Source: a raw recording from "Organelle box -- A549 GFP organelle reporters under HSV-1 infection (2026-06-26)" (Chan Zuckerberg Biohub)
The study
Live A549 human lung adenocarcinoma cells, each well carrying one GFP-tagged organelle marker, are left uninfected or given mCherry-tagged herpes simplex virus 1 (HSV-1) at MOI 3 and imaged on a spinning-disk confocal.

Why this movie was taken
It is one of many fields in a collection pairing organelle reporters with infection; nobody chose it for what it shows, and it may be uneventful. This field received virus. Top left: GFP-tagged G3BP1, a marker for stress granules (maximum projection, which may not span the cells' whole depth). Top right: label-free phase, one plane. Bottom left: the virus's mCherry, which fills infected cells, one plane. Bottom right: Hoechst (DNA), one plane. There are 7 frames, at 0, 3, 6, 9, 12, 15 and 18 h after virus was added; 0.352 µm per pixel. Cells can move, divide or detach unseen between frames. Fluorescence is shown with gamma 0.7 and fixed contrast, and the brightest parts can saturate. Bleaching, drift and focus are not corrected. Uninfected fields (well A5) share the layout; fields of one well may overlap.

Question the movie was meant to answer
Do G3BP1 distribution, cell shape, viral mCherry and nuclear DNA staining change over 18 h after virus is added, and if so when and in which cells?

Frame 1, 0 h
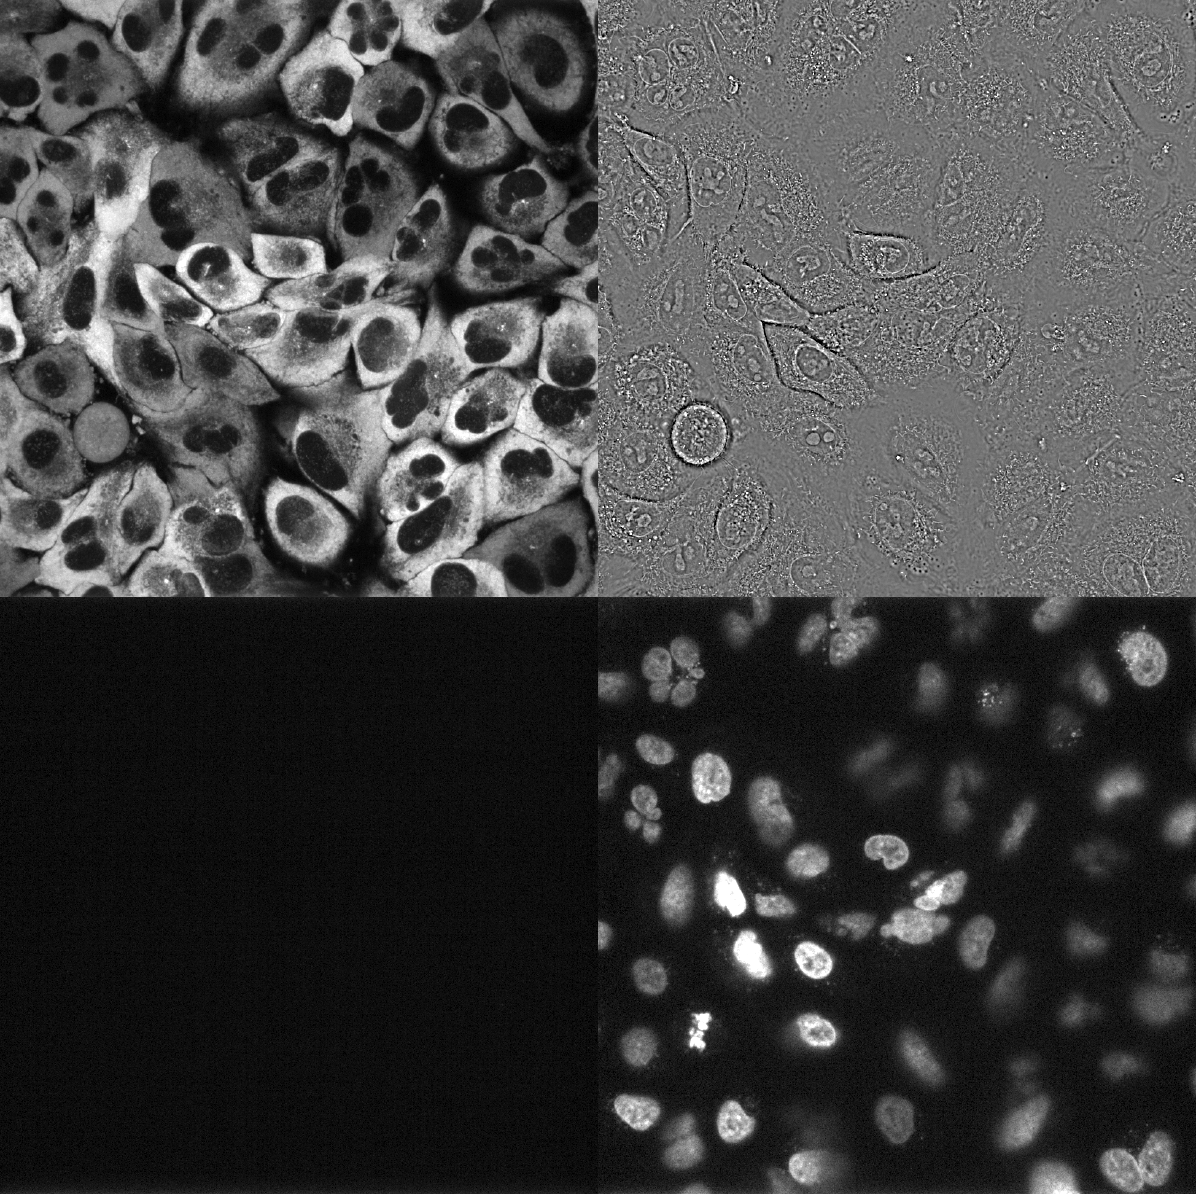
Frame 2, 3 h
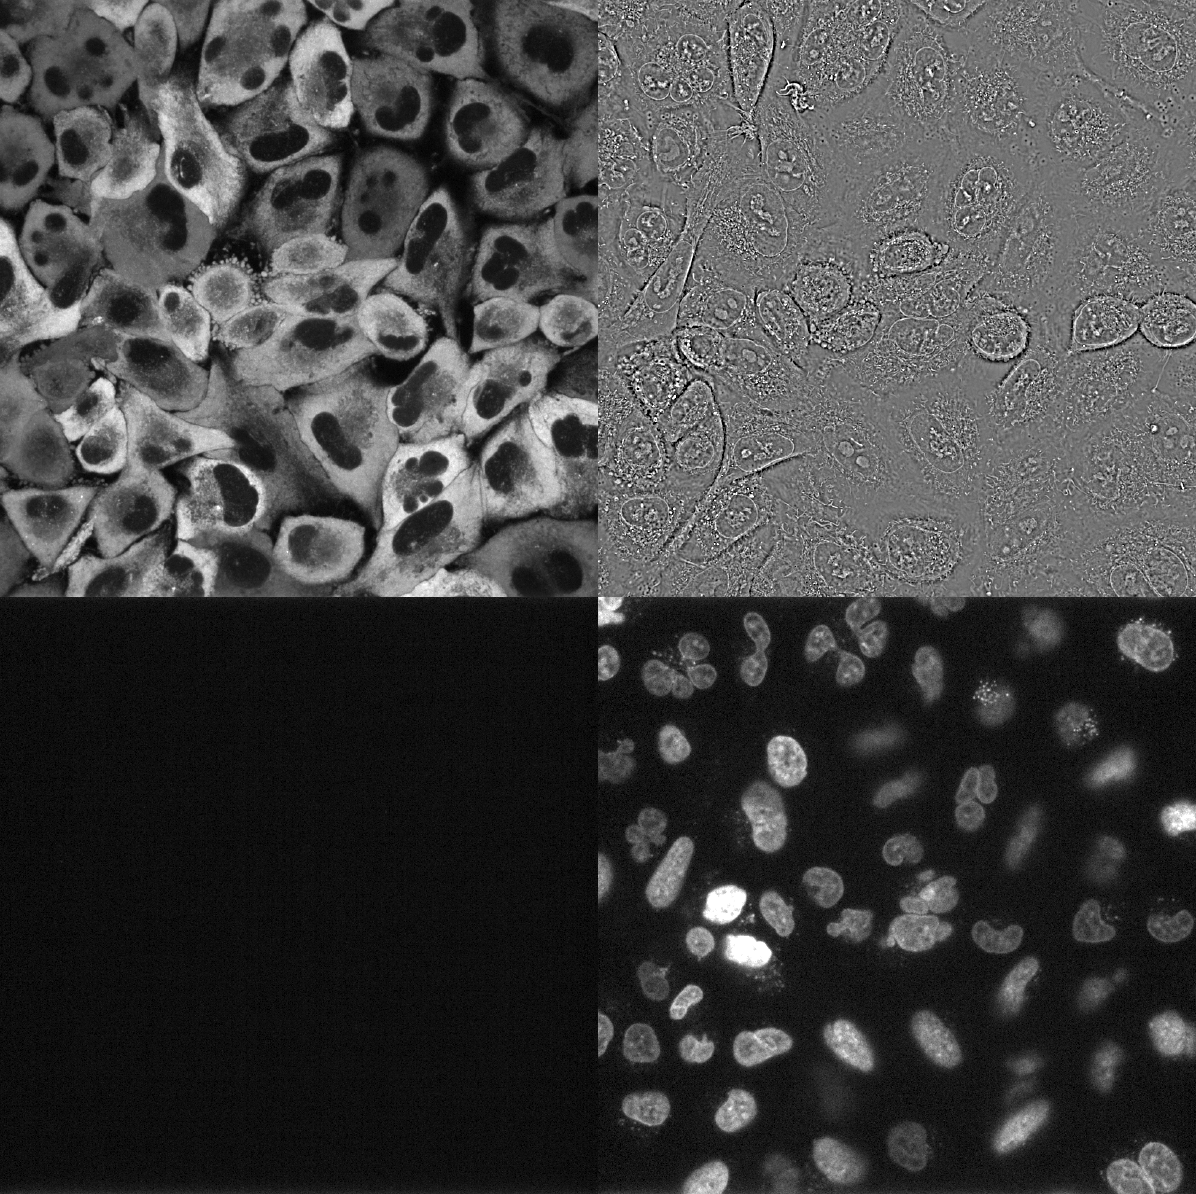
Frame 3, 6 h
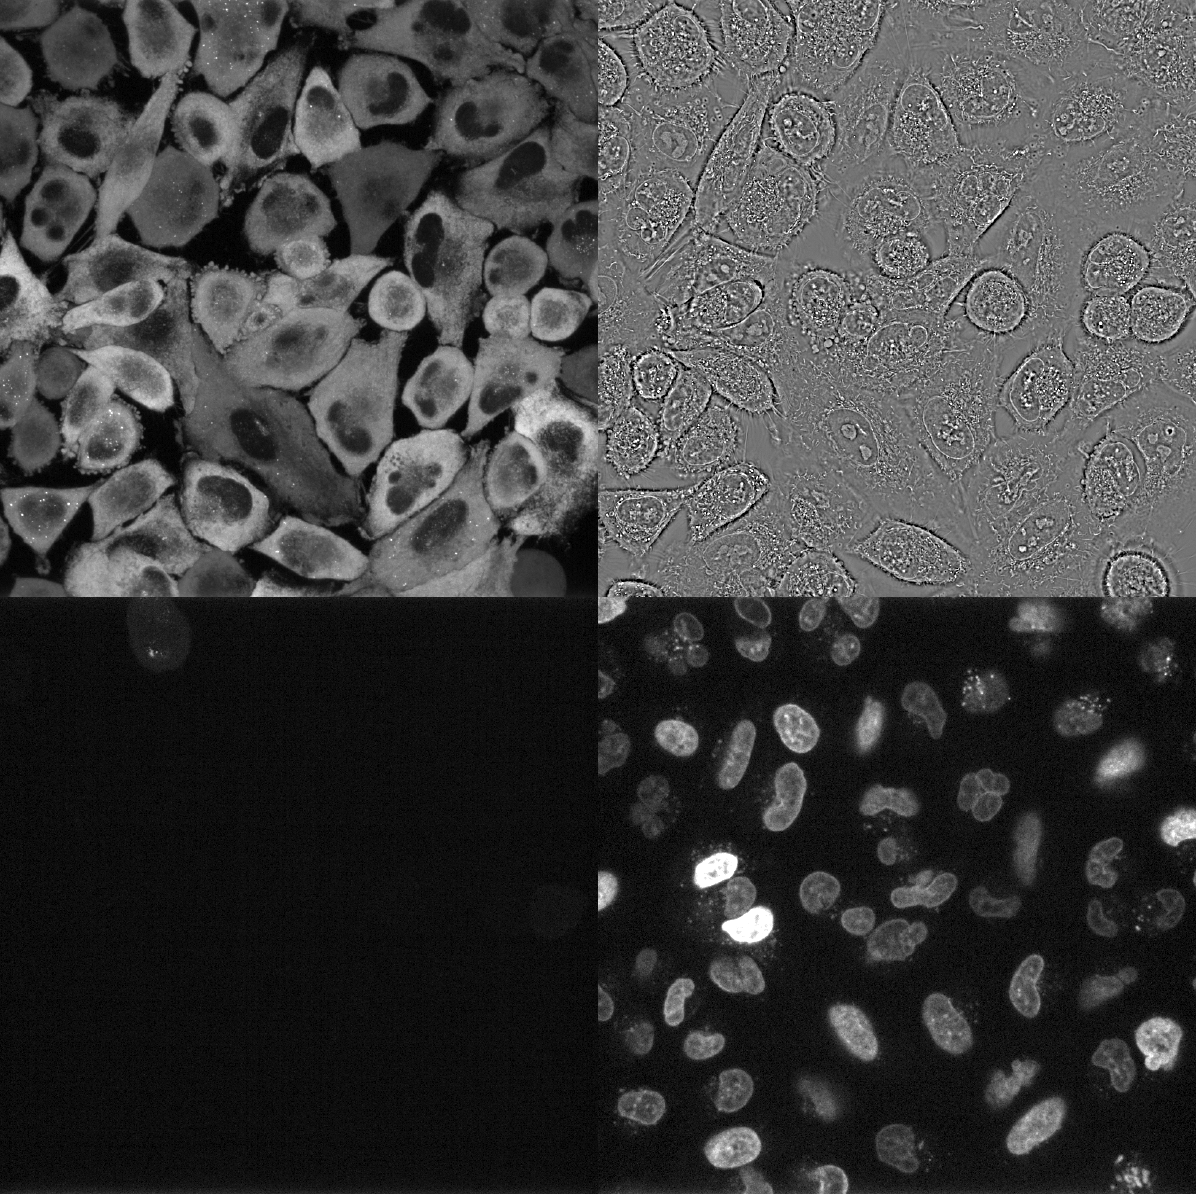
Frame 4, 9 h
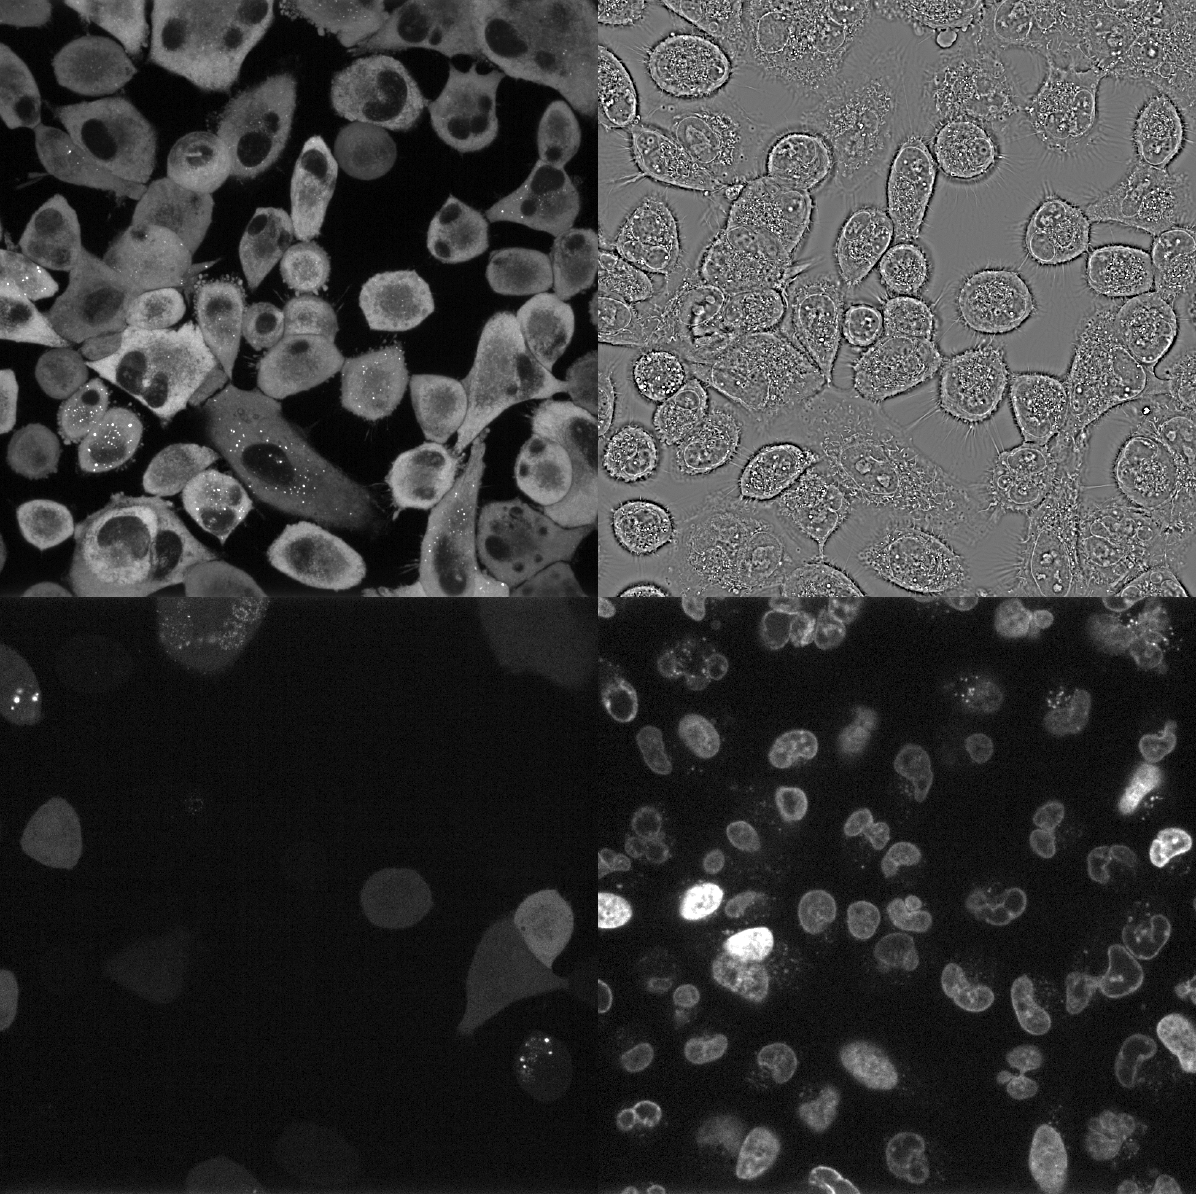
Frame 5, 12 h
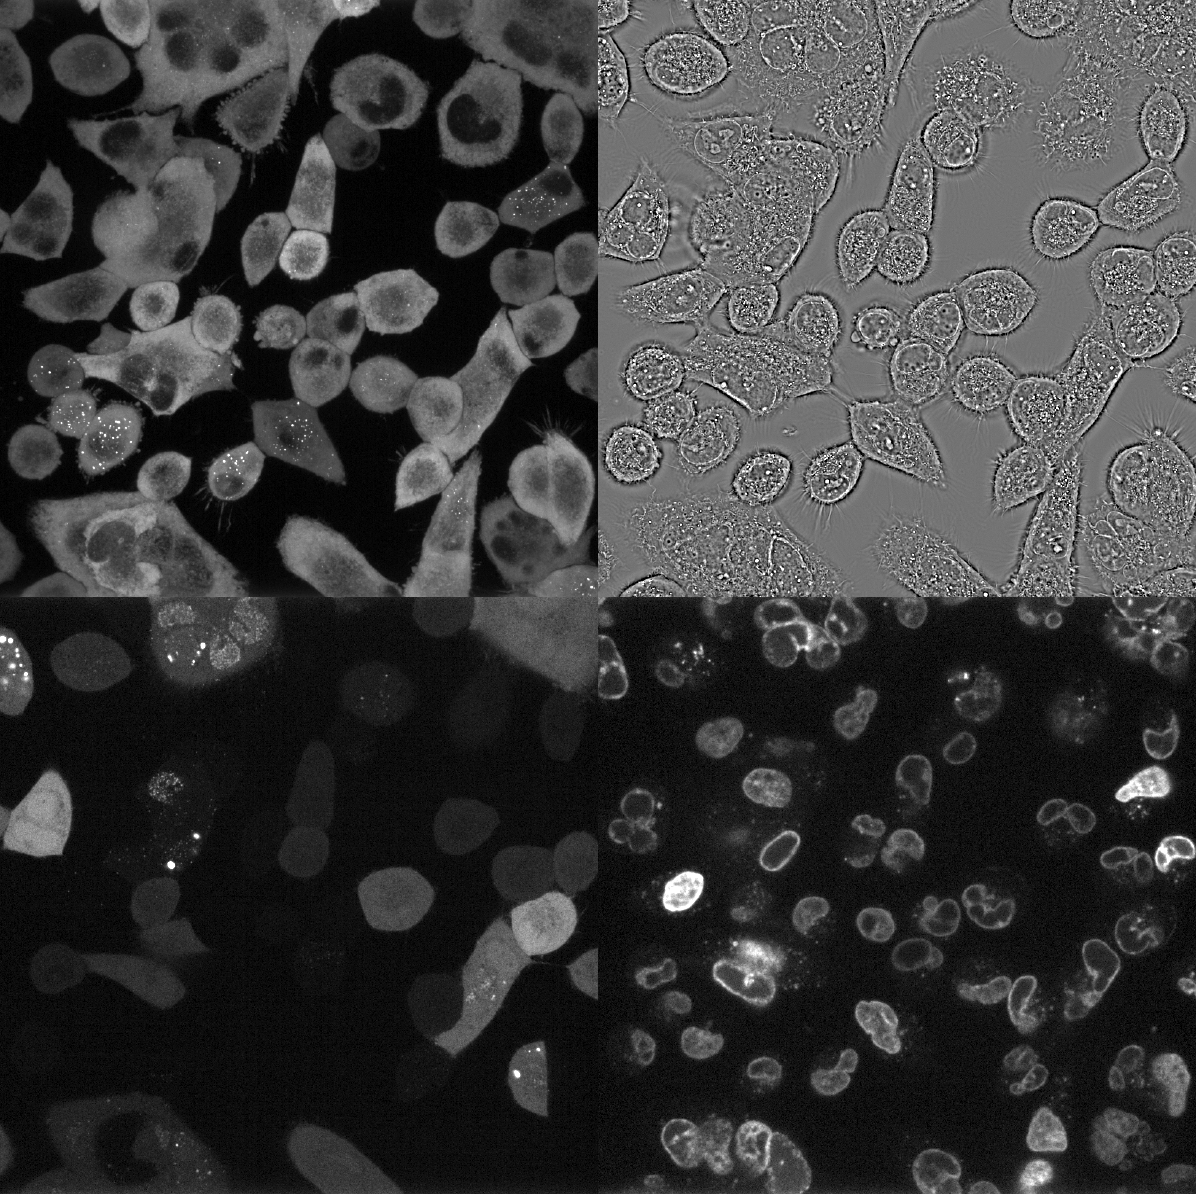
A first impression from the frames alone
G3BP1 condenses, disperses and condenses again in one multinucleate cell as viral expression rises. Seen: puncta at 6 h before its mCherry, almost none at 9 h when mCherry has appeared, dozens of fine puncta at 15 h, more prominent at 18 h. The cell was multinucleate at 0 h and probably absorbed a neighbour by 9 h. Known: late HSV-1 granules through STING and PERK have been reported in other cells (PMC13431489). Inference: two triggers may act in sequence, or fusion may dilute and then provoke the response. An overlapping cell could supply some puncta, and 3 h sampling may miss further cycles.

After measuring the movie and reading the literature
Stress specks vanish then return around apparent fusion
In one large herpes-exposed lung cell (1 of 1 followed in full), stress-protein specks were present at 6 h, nearly or wholly gone at 9 h after it apparently fused with an infected neighbour, and abundant by 15–18 h; why they went and came back was not tested.

What could not be tested comes first. Fusion is inferred, the cause of every change is unknown, and the whole on-off-on sequence was followed in one cell and shown in no other.

G3BP1 gathers into granules when translation stalls, which HSV-1 can both provoke and prevent. The first reader saw a multinucleate cell form, lose and regain granules. The counts bear this out: 18 puncta at 6 h, 0 at 9 h, 5 at 12 h, 62 at 15 h and 81 at 18 h. At looser thresholds 4 or 11 spots remain at 9 h, still the minimum of the series. Real 6 h puncta pasted into the 9 h cell are found 63 times in 80, against 66 in 80 at 6 h. Detection loss is thus unlikely. The GFP is a maximum projection that may not span the cell, so puncta outside its depth remain possible, as does overlap by a second cell.

The reader's 'one cell' needs correcting. At 6 h the granular cell has no viral signal, while its separate left neighbour has mCherry and no granules. By 9 h a single mCherry-filled cell occupies both places, with about as many nuclei as the pair. Apparent fusion therefore falls between the first episode and the gap. A cell swap at the cropped top edge is not excluded. Mean GFP is unchanged (0.227 and 0.237 before, 0.225 after), which argues against dilution of G3BP1 but not of an upstream signal.

Area-level data partly agree. In 4 of 4 infected fields, puncta at 9 h are scarcer in mCherry-positive than in mCherry-low area: pooled 1.9 against 12.4 per 1000 µm². The mCherry-positive density reaches 11.0 by 18 h. Two of 2 uninfected fields show no such rise. These are areas, not tracked cells: late puncta could be carried by cells that turn mCherry-positive while keeping granules.

Several results cut against a simple late trigger. At 18 h moderate-mCherry area has more puncta than high-mCherry area in 3 of 4 fields. One of 3 other syncytia, the one with most mCherry, stays nearly free of puncta; another rises steadily without a clear gap. The 6 h density in infected mCherry-low area (3.9–7.1) does not exceed uninfected 0 h values (5.5, 6.2).

There is no source paper. The nearest paper opened follows Sindbis virus, where granules precede the reporter, dissolve, and can recur (PMC6548403). Late HSV-1 granules at 24–36 h are known (PMC13431489). What is left as new is one event: granules gone at apparent fusion with an infected neighbour, then back. It deserves minute-scale imaging with a membrane marker before any mechanism is named.

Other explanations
1) Ordinary transience unrelated to fusion or mCherry (about 25%). For: granules form and dissolve within 1–2 h in Sindbis infection; only 1 full sequence; 3 h sampling. Against: mCherry-positive area is puncta-poor at 9 h in 4 of 4 infected fields.
2) Cell swap: the punctate cell left through the top edge and the 9 h cell is the infected neighbour spread rightward (about 13%). For: cropped cell, 3 h gap, retracting cells. Against: number and mixture of nuclei, size and position at 9 h, no other punctate multinucleate cell found. Not excluded.
3) Fusion dilutes an upstream signal rather than bringing a suppressor (about 9%). For: larger shared cytoplasm. Against dilution of G3BP1 itself: mean GFP 0.227 and 0.237 before, 0.225 after. That does not test dilution of the signal.
4) Projection, focus or detection (about 3%). The projection may miss depth, and at z>4 some spots remain at 9 h; injection and bright puncta in other cells argue against detection loss.
5) Late puncta are aggregates of sick cells, not stress granules: open under every reading; no eIF3, poly(A) or cycloheximide test possible here.

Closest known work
Nearest: PMC6548403 (opened, passages): Sindbis virus, live ZAP-GFP with nsP3-mCherry. Granules are transient (about 1–2 h), precede viral protein, and repeated formation and dissolution was seen, mostly in cells that never became reporter-positive. Same: granules before reporter, and multiple cycles in one cell. Differs: RNA virus, ZAP in U2OS, no fusion in the passages read.
PMC13431489 (opened): HSV-1, GFP-G3BP1 HT1080, MOI 1; % cells with granules rises at 24 and 36 h, needs replication, STING/PERK dependent. Differs: no per-cell reporter or early phase in passages read.
PMC8976915 (opened): feline calicivirus; G3BP1 granules in uninfected bystanders, gone within 20 min of stimulus removal.
PMC11083458 (opened): granules documented in vhs-knockout HSV; cites Finnen 2014 (not opened).
PMC3230854 (opened): cites HSV-1 γ34.5 reversing eIF2α phosphorylation.
PMC13387004 (opened): cites Ruggieri 2012, oscillating granules in virus infection (not opened).
PMC9327678 (opened): no PABPC1 foci in HSV-1 vhs-GFP infection, which runs against frequent late granules.
PMC5962101 (opened): HSV-1 syncytia; fusion described as rare for wild type.
Left as new: disappearance of G3BP1 granules at the apparent fusion with an HSV-1-positive cell, and their later return, in 1 event.

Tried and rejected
Loose spot detector: rejected, counts texture (1440 at 0 h). Field-wide focus loss at 9 h: disfavoured by injection and other cells. Bleed-through: disfavoured. Field overlap: correlation not properly normalised (above 1), so no conclusion; fields may not be independent.
Other syncytia, 9/12/15/18 h: other2 (C_5_5) 2, 1, 11, 44; other4 (C_5_2) 5, 10, 16, 33; other3 (B_5_5) 0, 3, 2, 1 despite highest mCherry (0.54 at 18 h). other4 shows a steady rise with no clear gap. Their pre-fusion puncta could not be assigned to partners, so none tests the first half of the sequence. 
Uninfected fields, 0–18 h: A_5_2 5.5, 4.4, 0.8, 1.9, 2.4, 2.1, 1.3; A_5_1 6.2, 4.5, 2.1, 4.4, 4.7, 3.2, 1.6. No uninfected multinucleate cell was outlined separately. 
A check returned nothing; rerun as a check. Tests needed but impossible here: membrane dye, minute-scale z-stacks, p-eIF2α, eIF3 or poly(A), kinase inhibitors.

